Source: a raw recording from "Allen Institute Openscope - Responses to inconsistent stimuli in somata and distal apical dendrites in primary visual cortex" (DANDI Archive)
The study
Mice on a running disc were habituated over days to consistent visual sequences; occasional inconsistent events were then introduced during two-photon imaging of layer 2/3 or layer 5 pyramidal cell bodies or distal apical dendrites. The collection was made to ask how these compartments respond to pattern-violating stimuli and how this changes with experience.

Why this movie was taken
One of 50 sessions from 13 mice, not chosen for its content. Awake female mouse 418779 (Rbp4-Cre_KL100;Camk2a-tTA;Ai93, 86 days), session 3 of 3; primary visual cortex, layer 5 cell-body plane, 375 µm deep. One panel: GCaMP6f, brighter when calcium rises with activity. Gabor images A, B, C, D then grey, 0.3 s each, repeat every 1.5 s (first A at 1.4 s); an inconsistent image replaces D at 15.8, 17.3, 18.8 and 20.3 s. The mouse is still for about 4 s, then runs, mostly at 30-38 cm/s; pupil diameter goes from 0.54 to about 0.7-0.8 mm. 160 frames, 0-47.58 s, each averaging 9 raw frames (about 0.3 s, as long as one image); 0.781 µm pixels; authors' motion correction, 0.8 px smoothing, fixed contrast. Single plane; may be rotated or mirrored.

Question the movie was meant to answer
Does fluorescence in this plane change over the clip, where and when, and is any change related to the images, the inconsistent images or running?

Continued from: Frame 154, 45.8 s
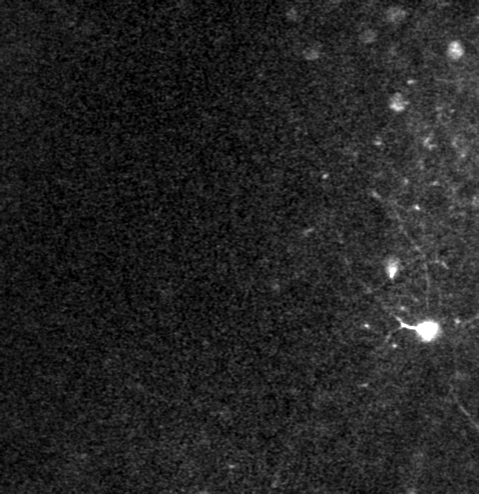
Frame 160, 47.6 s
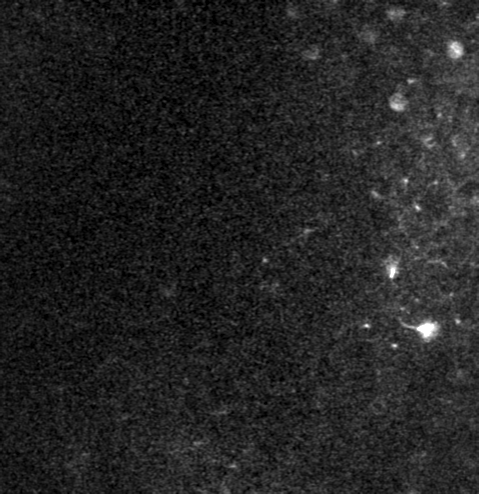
The persistently active layer 5 soma recovers from its third episode, again losing dendritic calcium first: its thin branches are nearly gone by 46.1 s and its main process is faint by 46.7 s, while the cell body shrinks until 47.3 s but keeps a saturated core. Its process is slightly clearer at 47.6 s, which could be a small burst or focal shift.

Near A onset at 46.4 s, a neuron at the upper edge brightens along a long, beaded dendrite. The branch fades by 46.7 s while its source stays bright slightly longer, fitting a brief burst.

The small profile between the bright centres flares with its curved process at 47.0 s, during C, and is weak by 47.3 s. Over the clip it has responded to 17 of 31 C images and to no other, so it is image-timed though unreliable.

Overall, firing during running is sparse and differs from cell to cell, but it is not random in time: some cells fire near B, some near C and others as D ends. No response common to the population, or shared across the four violations, is visible; the short still baseline leaves a running effect unresolved.

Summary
Layer 5 pyramidal neurons integrate visual and contextual input. When they spike, calcium enters the soma and dendrites, and GCaMP6f reports it. Here they fire sparsely in brief bursts that differ from cell to cell, and several cells keep a preferred place in the image sequence. A small profile between two bright cells flares only during C, in 17 of 31 cycles. A farther small profile also flares near C, in 8 cycles, and a lower soma near B, in 7. A knobby arbor (2.7, 5.7, 13.2, 32.9, 37.1-37.4, 38.9 and, weakly, 43.4 s; also 0.0 s, before any image), a second trunk-like neuron with a straight process (5.7-6.3, 29.6, 32.6, 35.6 and 40.1 s) and a star-shaped neuron (4.2, 35.6, 38.6 and 43.1-43.4 s) mostly start firing as D gives way to grey. A persistently bright soma has strong episodes at 23.0-23.6, 38.0-38.9 and 44.9-45.8 s without a clear image preference. Branches brighten with the soma, probably through back-propagating spikes, but clear within about 0.3-0.6 s, while somata stay loaded for longer. Close coupling of soma and dendrites, independent of visual stimulation and locomotion, is known for layer 5 in this area [PMC6974354].

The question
The movie answers this partly. Fluorescence clearly changes, in individual somata and dendrites. Some of it is related to the images: 33 small spots follow the 1.5 s cycle, compared with 0-3 when the same recording is folded at 1.2, 1.8 or 2.1 s, and none in two movies of this mouse watching flowing squares, which have no such cycle. Another mouse seeing Gabor images shows it too. I saw no consistent response to the inconsistent images. The trunk-like profile that flared at 16.2 s, after the first, had fired at the same phase at 2.7 and 7.2 s. A neuron and other dendrites fired right after the fourth, at 20.6 s, but the second and third were followed by little. Running onset at about 4 s is followed by several bursts up to 6.9 s, then near silence from 7.8 to 9.0 s despite continued running; one onset and 4 s of stillness cannot settle its effect. Four violations, 0.3 s frames, small focal shifts and few visible cells mean that weak responses could have been missed.

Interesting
1. The small C profile and the farther one usually respond in opposite cycles: seven of the farther one's eight flares come when the first is silent, and only at 42.5 s do both respond. The lower soma at B is followed by the C profile in six of seven cycles. The patches' mean orientation varies between repeats, and most mouse visual cortex neurons are orientation selective [PMC5039332], so orientation tuning may decide who responds. I am confident of the timing, less of the cause. Sorting cycles by orientation would test it.

2. Several cells fire as D ends. This could be a delayed response to D, a response to its removal, or sequence position; calcium signals lag spikes, so a neighbouring image cannot be excluded. Confidence is moderate. Shuffled image order and longer grey gaps, recorded at full frame rate, would separate these.

3. The star neuron and the knobby neuron brighten together near 38.6 and 43.4 s, although the knobby one fires alone at 13.5, 32.9 and 37.4 s. They are therefore separate cells that probably share intermittent input; a common preference for the end of D would also do this. Correlations after removing the image response, and paired recordings, could tell.

